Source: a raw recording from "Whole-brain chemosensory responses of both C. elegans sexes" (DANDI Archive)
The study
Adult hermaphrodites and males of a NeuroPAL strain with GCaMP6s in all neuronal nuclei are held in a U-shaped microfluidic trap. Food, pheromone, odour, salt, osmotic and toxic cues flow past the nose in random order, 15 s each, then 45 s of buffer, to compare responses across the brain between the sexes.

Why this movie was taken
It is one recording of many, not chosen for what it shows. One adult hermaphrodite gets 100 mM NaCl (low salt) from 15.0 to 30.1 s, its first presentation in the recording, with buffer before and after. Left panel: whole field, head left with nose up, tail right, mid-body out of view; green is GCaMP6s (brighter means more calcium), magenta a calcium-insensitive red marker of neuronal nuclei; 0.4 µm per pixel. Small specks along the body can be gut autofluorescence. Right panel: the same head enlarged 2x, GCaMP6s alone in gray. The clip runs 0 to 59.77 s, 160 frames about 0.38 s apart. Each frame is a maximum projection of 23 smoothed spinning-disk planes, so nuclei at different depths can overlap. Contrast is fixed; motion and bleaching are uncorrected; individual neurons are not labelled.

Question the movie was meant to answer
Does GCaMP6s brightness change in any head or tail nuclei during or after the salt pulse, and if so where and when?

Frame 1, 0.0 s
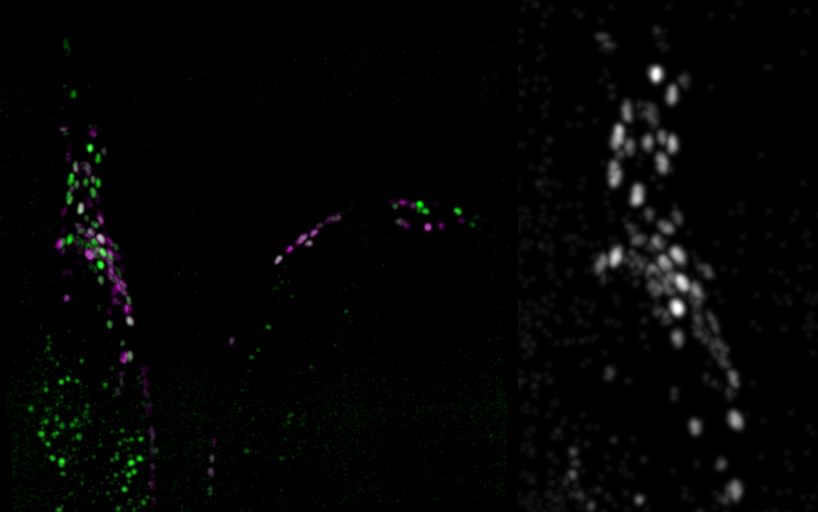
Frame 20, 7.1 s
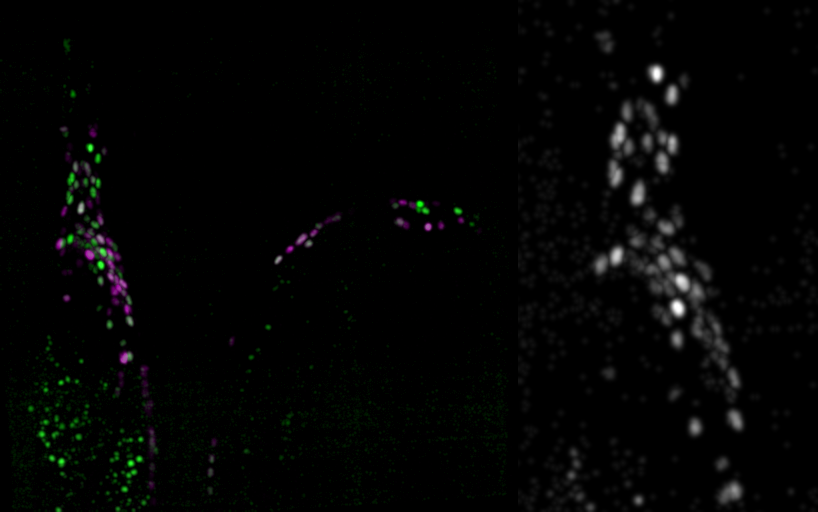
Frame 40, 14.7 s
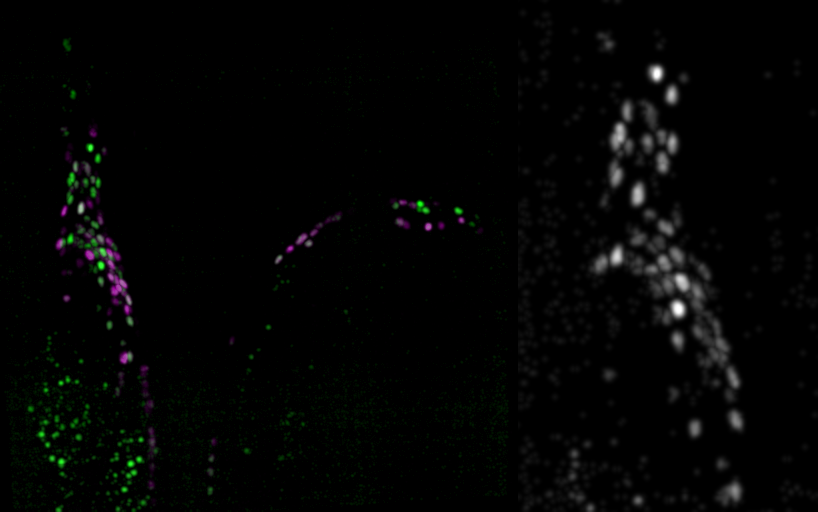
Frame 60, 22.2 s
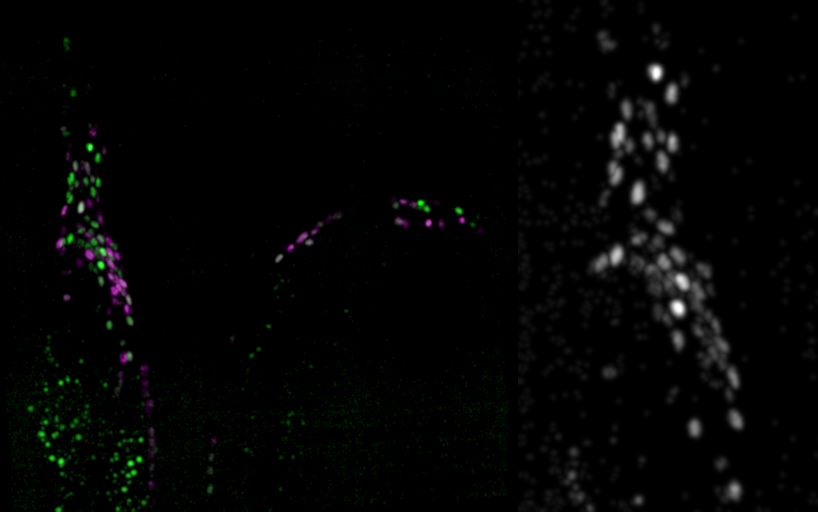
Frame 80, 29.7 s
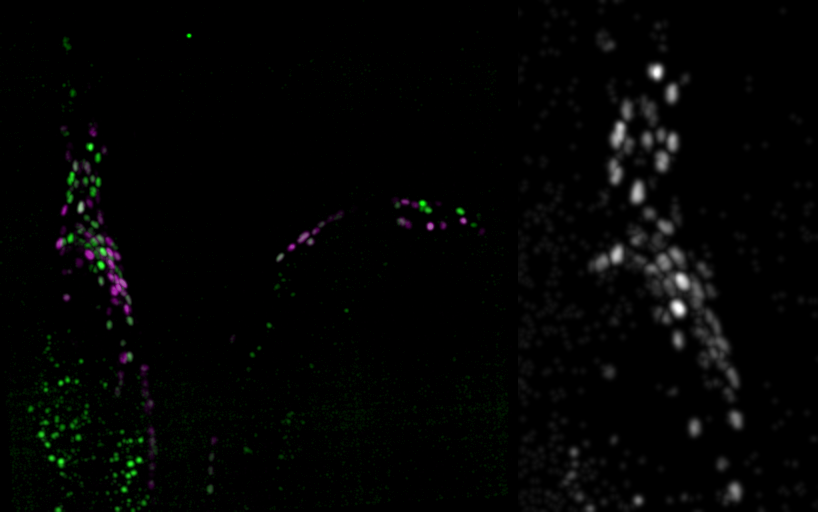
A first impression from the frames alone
The marker described as calcium-insensitive carries the activity, and the GCaMP6s-labelled signal is nearly static. Seen: single nuclei in the marker labelled calcium-insensitive rise and fall smoothly, up to severalfold, with neighbours moving oppositely. The enlarged head in the GCaMP6s-labelled signal looks almost unchanged, including its brightest nuclei, and follows the same cells at about a tenth of the size (notes). Knowledge: bleaching or movement of the whole animal cannot give opposite changes in neighbouring cells. Inference: the channel labels are probably exchanged, with some leakage between them. Anyone analysing the labelled GCaMP6s channel would conclude that the worm hardly responds. Local depth movement is a weaker alternative, because the changes last for many seconds without visible displacement.

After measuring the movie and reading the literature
Calcium signal sits in the supposedly inert channel
In six worm recordings, 100 of 111 clearly changing nuclei changed at least five times more in the colour labelled as an inert marker than in the colour labelled as the calcium sensor, so the two labels have probably been exchanged.

The decisive test, reading the filters and channel order, cannot be run: the raw metadata leave them blank and the paper could not be opened. What follows rests on the projected pixels.

The movie should show calcium in green and an inert nuclear marker in magenta. Counted with one criterion for both colours, 111 of 445 nuclei in six worms change clearly; 100 of them change at least five times more in magenta, 8 change one to five times more, and 3 change more in green. The three exceptions lie in one moving tail, and most of their green change disappears when the measurement tolerates small shifts. In the main movie one nucleus falls from the display ceiling to 3.2 raw units and another swings between 5 and 18, while green at the second stays near 1.4-2.3. An injected 30% pulse in the bright green nuclei would have been detected.

The green signal follows magenta at 5-7% in all six worms, as optical leak would. The direction is set by brightness: if green were the source, magenta should be about 16 times brighter than green everywhere, and 60-77% of nuclei break that in every movie. Movement should change both colours by similar fractions; it does in tail nuclei, but not in three head nuclei checked, whose green position is stable to 0.5-1.3 px. Bleaching is about 10%. Projection can overlap nuclei, but both colours are projected alike.

Several results do not support the reading or limit it. Fold change alone does not separate the colours. In three quieter worms the brightest green nuclei vary slightly more in green than in magenta. A single 6% leak fits imperfectly. Stimulus locking over all cells is not above placebo in the main movie. Four head spots respond to salt arrival and removal, resembling published ASEL and ASER behaviour, but identity is unknown and none was found in the other two low-salt worms. Opposed close neighbours are uncommon (1 of 41 pairs). Gut specks are brighter in green in five of six movies, while published gut fluorescence is weak under 561 nm; this is the main argument for the stated labels.

Seen: the large changes are in the channel called inert. Inferred: they are calcium (96%) and the labels were exchanged (80%), somewhere between microscope and movie. This is a labelling fault, not biology. For these six movies, the green and gray panels should not be read as calcium until the channel order is checked.

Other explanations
1. Labels correct; exchange only apparent because G is not a plain red channel but R still carries GCaMP6s (short-wavelength or mixed NeuroPAL channel): about 16%. Bright gut in G supports it; metadata cannot decide. Activity would still be in R.

2. Labels correct, R changes caused by depth movement or focus: about 1%. G at the same position stays steady, with centroids within 0.5-1.3 px, in 3 of 3 nuclei checked. Maximum projection can hide or overlap nuclei, but movement should change both channels by similar fractions, as brief dips in one tail nucleus do and as y211,x459 does (r 0.97, similar CV).

3. Bleaching or photoswitching of a red protein: about 1%. Total R falls 10% and G 8%; cells also rise and oscillate.

4. R is a leaked copy of a true GCaMP6s channel G: under 1%; fails in 60-77% of nuclei.

5. R is photoconverted red GCaMP, labels correct: about 1%. It keeps calcium sensitivity but responds less than the green form (PMC4575167); here R responds far more.

6. Display or excerpting: about 1%. Contrast is fixed and was inverted; frames have no jumps that match the changes. Clipping hides R changes and was excluded from the count.

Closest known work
Nearest opened: PMC11228852 (TWISP; passages). Same: NeuroPAL with GCaMP6s, neurons segmented on static TagRFP-T and calcium read from GCaMP6s. Differs: here the dynamic channel is the one labelled red. What is left as new is only the mislabelling of these movies; no biology.

PMC9440141 (passages): NeuroPAL constructs, pan-neuronal TagRFP-T with mNeptune2.5 and CyOFP1 in subsets; could explain very bright static nuclei in G (inference).

PMC6333676 (passages): ASEL brief response to NaCl upstep, ASER lasting response to downstep. Same: onset and removal responses in R in the main movie. Differs: identities unknown, both in one projected spot.

PMC11708769 (passages): gut autofluorescence spectra; mildly against the exchange. PMC4931842 (passages): red gut autofluorescence exists. PMC4575167 (passages): red photoconversion of GCaMP; does not fit. PMC10494711 (the PMC id tried from memory for the NeuroPAL paper): not available.

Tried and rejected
Fold change alone: does not separate channels (main median R 1.50, G 1.53; G is higher than R in the median of all six movies), because dim G nuclei are dominated by leak and noise.

CV of the brightest G nuclei: supports the reading in the main movie, but in rec_16066979, rec_16066947 and rec_16066967 the median CV is slightly higher in G than in R (0.054/0.046, 0.055/0.051, 0.065/0.056); these worms have few active cells.

Population stimulus locking in R: not above placebo in the main movie (16 on, 17 off; placebo 6-22). Suggestive in rec_16066953 only (15 at onset, placebo maximum 11), where G also has 4 against a maximum of 2. For the male, 21 at onset against a maximum of 19.

Onset-plus-removal cells in the two other low-salt worms: 0.

Gut brightness as a decider: ambiguous and mildly contrary.

First decoding of R (255 scale instead of 165) was wrong and corrected from a check on. Two flat off-tissue spots gave NaN or fixed floors; they do not enter the a check count.

